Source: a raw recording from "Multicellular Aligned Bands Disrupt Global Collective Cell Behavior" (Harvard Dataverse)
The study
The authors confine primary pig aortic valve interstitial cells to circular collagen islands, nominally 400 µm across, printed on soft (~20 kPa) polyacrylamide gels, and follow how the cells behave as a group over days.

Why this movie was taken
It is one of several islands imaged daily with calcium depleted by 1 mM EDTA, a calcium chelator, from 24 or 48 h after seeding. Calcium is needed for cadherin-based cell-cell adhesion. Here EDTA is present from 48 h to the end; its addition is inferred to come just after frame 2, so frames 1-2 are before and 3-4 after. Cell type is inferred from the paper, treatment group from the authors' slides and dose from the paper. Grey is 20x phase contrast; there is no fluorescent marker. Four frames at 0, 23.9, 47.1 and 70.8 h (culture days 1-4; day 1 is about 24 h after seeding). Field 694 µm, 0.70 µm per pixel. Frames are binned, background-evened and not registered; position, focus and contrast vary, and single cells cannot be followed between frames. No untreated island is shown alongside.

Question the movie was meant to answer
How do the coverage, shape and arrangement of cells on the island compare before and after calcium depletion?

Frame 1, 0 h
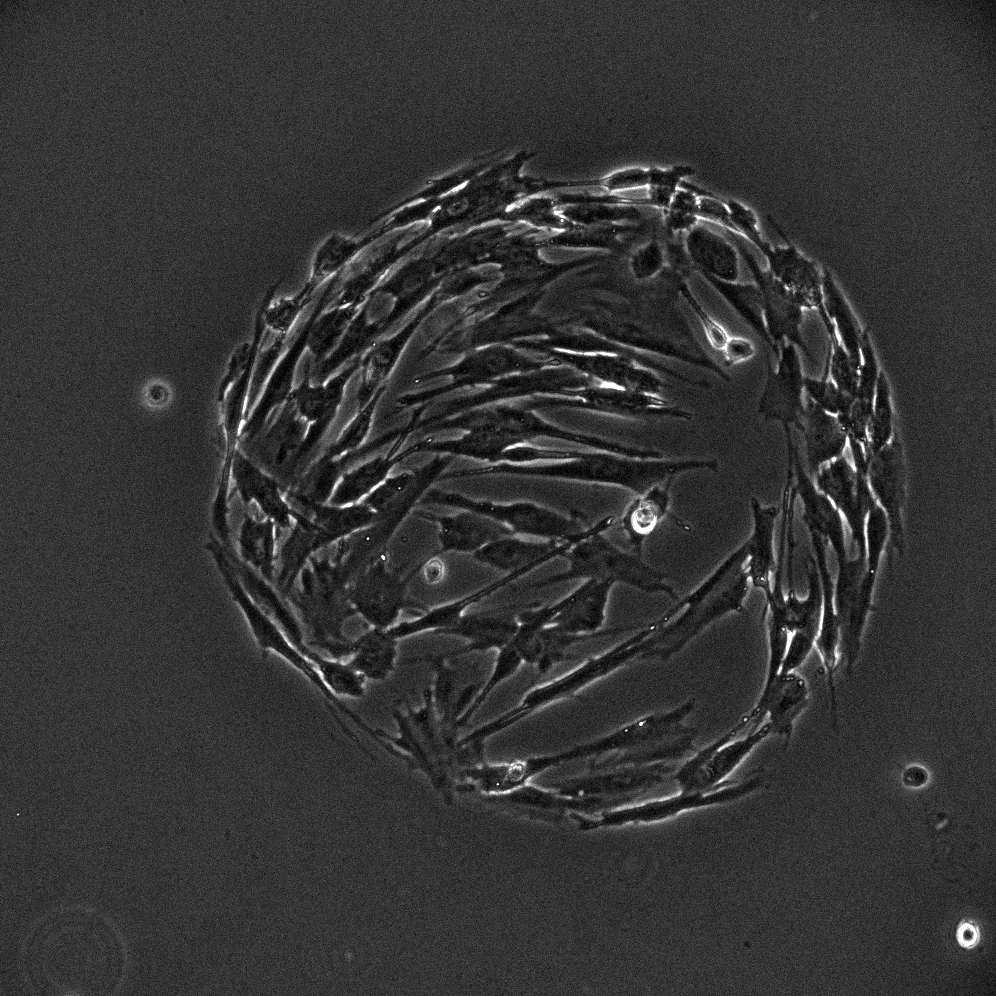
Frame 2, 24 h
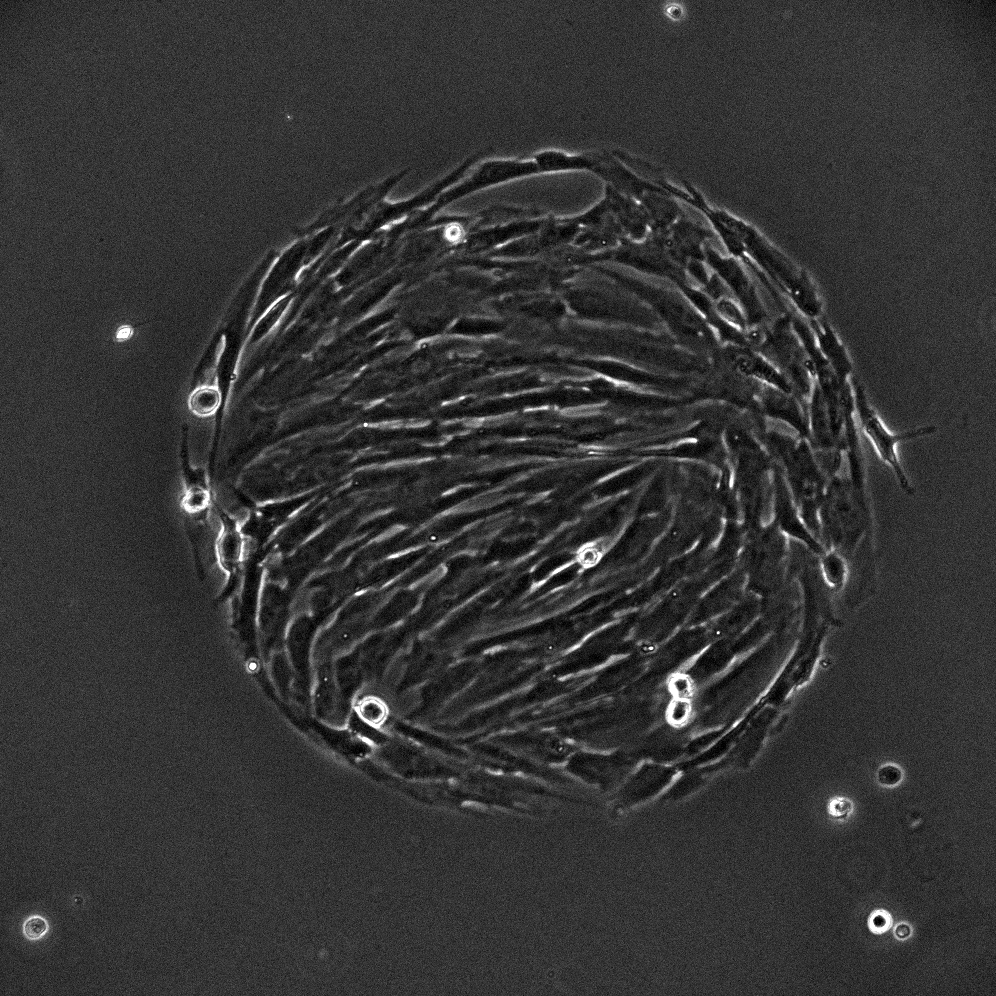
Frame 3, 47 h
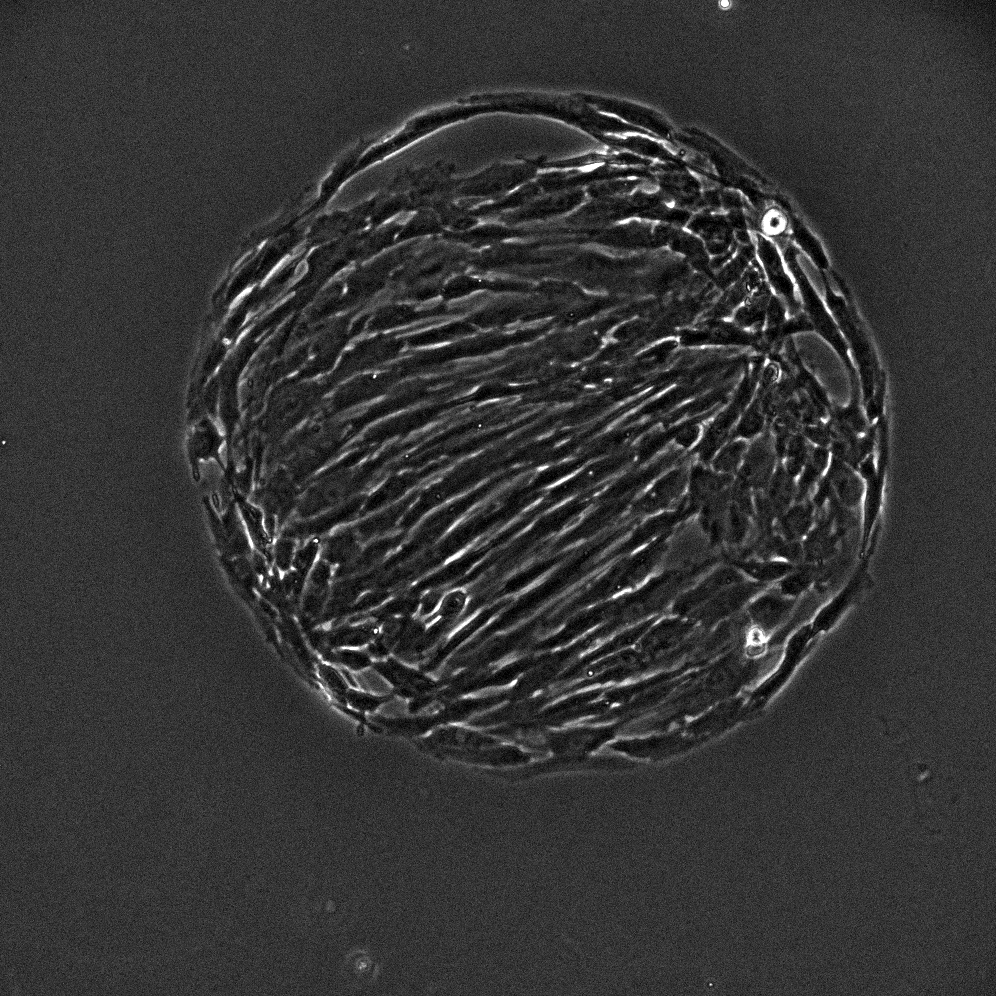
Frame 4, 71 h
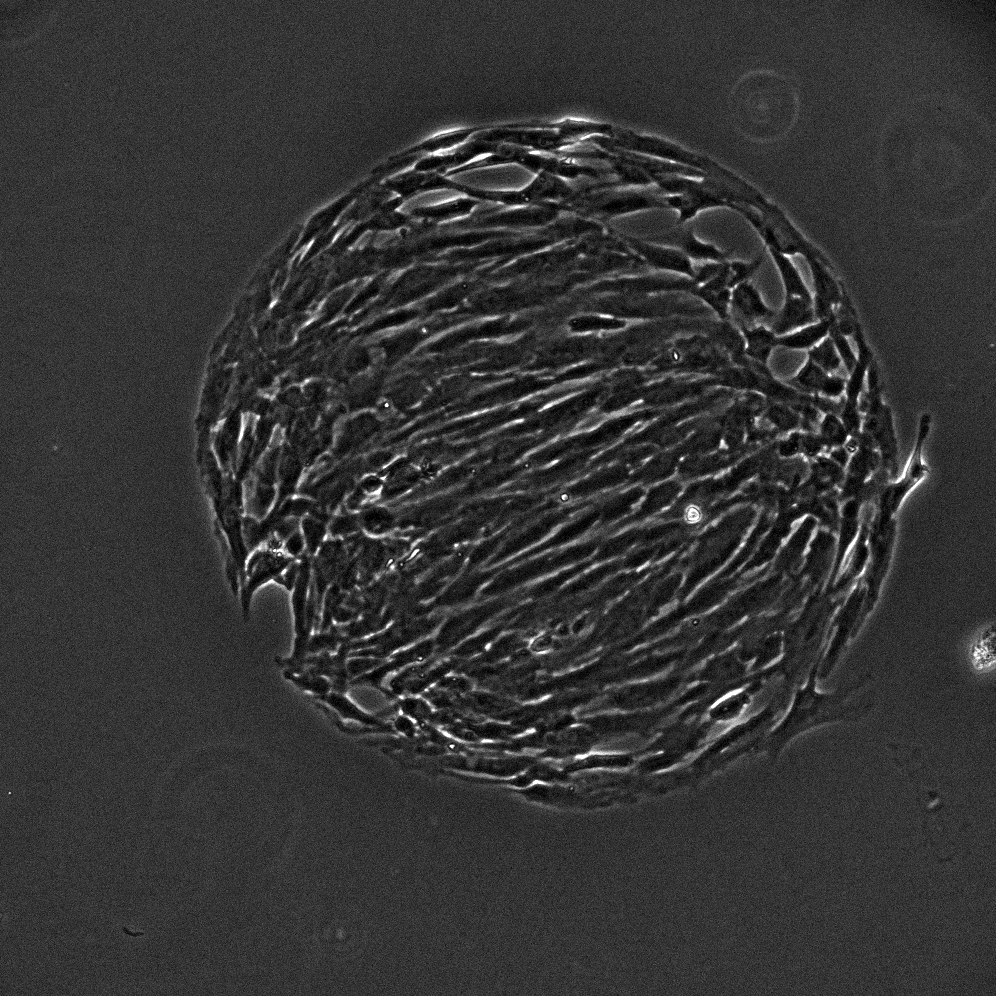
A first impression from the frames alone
The shared interior axis turns shallower under presumed EDTA, and the disordered patches at its ends shift the same way. At 47 h the central cells run steeply oblique, by eye about 35-40° from the horizontal. At 71 h they run at about 20-30°. The patches of short, mixed cells where this axis meets the rim shift in the same sense: from upper right toward mid-right, and from low on the left rim to higher on it. Dish rotation is unlikely, because a faint mark on the gel off the lower right of the island keeps nearly the same offset from the island centre in the four frames. Elongated cells confined in discs are known to behave as a nematic with a pair of half-integer defects near the edge. A collective turn of axis and defect pair in a confluent layer would mean the sheet is still fluid, not frozen, and can reorient together while calcium is presumably low. The earlier notes describe the axis as simply held. Angles were judged by eye from contact sheets, and neighbour replacement, not coordinated turning, could produce the same change.

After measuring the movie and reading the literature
Claimed turn of confined heart-valve cells is slight
On one round island of heart-valve cells kept presumably low in calcium, the shared direction of the cells shifted by only about 3 degrees between days 3 and 4, far less than first judged by eye and less than its variation across the island, so a collective turn is not shown.

Two tests that the claim needs could not be run: following cells between daily frames, to show that they turn together, and comparing with untreated islands, to involve calcium. A third, whether the axis change exceeds its spatial spread, came out against it.

Elongated valve cells on a round island line up with its edge and share one direction across the middle. The first reader thought this direction turned by more than ten degrees from day 3 to day 4, and that disordered patches at its two ends moved with it.

In this one island and one interval, most of that turn disappears on measurement. The interior axis goes from 27.8 to 24.6 degrees. The paired change is -3.1 degrees, 95% interval -5.6 to -0.4, and -3 to -6 across sixteen filter settings; an imposed 12 degree rotation is read exactly. Interior directions vary by 9 to 13 degrees. The steep angle seen by eye belongs to the lower half of the day 3 island.

The small shift is uneven. Three quadrants become shallower and one slightly steeper. The left patch moves 15 to 17 degrees up the rim, as claimed, but also grows; the right patch keeps its mean position. A two-defect fit moves one defect and not the other.

Could imaging have made it? The gel mark's bearing changes by 0.2 degrees, so dish rotation cannot explain the claimed turn. Patch matching leaves up to 2 degrees open, and binning, background evening and focus change texture, so part of a 3 degree shift could be imaging. Two daily stills also cannot separate turning from cells being replaced.

Against my reading that the layout is held: the sign is stable, the interval excludes zero, and in 2 of 5 other EDTA islands the central axis changes by 9 to 12 degrees, in opposite directions (a third does so only when a wider area is used), with no dish rotation. 'Held' therefore applies to this island alone. Earlier changes here were larger and in the other sense, the first before the inferred EDTA addition.

The best account is a largely held layout with slow local remodelling (about 75%); the mechanism is inference.

The nearest opened paper shows confined fibroblasts under the chelator EGTA lining up along the rim; another reviews two half-defects in discs. What is left as new is a few-degree shift. The record reports no axis tracking, and the source paper could not be opened.

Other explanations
1. A coordinated turn of axis and defect pair (sheet fluid). For: same sign in three quadrants, left patch and right fitted defect clockwise, interval excludes zero. Against: only about 3 deg, upper-left quadrant opposite, right patch mean and left fitted defect unmoved. The needed test, following cells between frames or hourly imaging, cannot be run. About 15%.
2. Imaging only: residual rotation, focus or texture sampling. For: patch matching cannot separate 0 from -2 deg, and focus differs between visits. Against: mark bearing changes 0.2 deg, and shift survives filters and centre jitter. About 10%.
3. EDTA effect: not testable without untreated islands. The earlier changes here (+8.5 and +9.4 deg) go the other way, and the first precedes the inferred addition.

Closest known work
Nearest opened: PMC8478414 (passages): rat embryonic fibroblasts on circular islands, EGTA at 24 h, examined at 48 h; boundary cells more circumferentially aligned. Same: confined fibroblast-like cells keep aligned order under calcium chelation. Differs: cell type, chelator, rigid substrate, no axis followed over days.
PMC8767198 (passages): reviews Duclos et al. (original not opened): spindle-shaped cells in a disc form two +1/2 defects. Same layout. Differs: static, no calcium depletion, no axis change.
PMC5789434 (abstract opening only): theory of half-integer defects near the boundary with a uniform interior. Not cells.
Left as new: only a few-degree axis shift between two days in one EDTA-group island, of no shown significance.

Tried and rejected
Dish rotation of the claimed size: rejected. First segmentation gave ragged centres; matched-disc fits were used instead. Automatic circles failed on sparse frames 3-4 of both 24 h movies; hand-placed circles were used. A first low-coherence measure gave 12 to 16 deg on the right, opposite to the claim but mixed with voids, so voids were masked. Rim disorder cross-correlation peaked broadly at +15 deg, opposite to the claim (0.49 vs 0.44 at zero), uninformative. The frame 3 fit put the left defect at the allowed limit, radius 1.15, so it is weakly constrained. Mark matching in 24h_A1_ROI13 was poor (NCC 0.27, 0.42), so its zero rotation is unreliable; 24h_A1_ROI12 had no usable mark. Unpaired error suggested the shift was within noise; the paired bootstrap did not agree and replaced it.

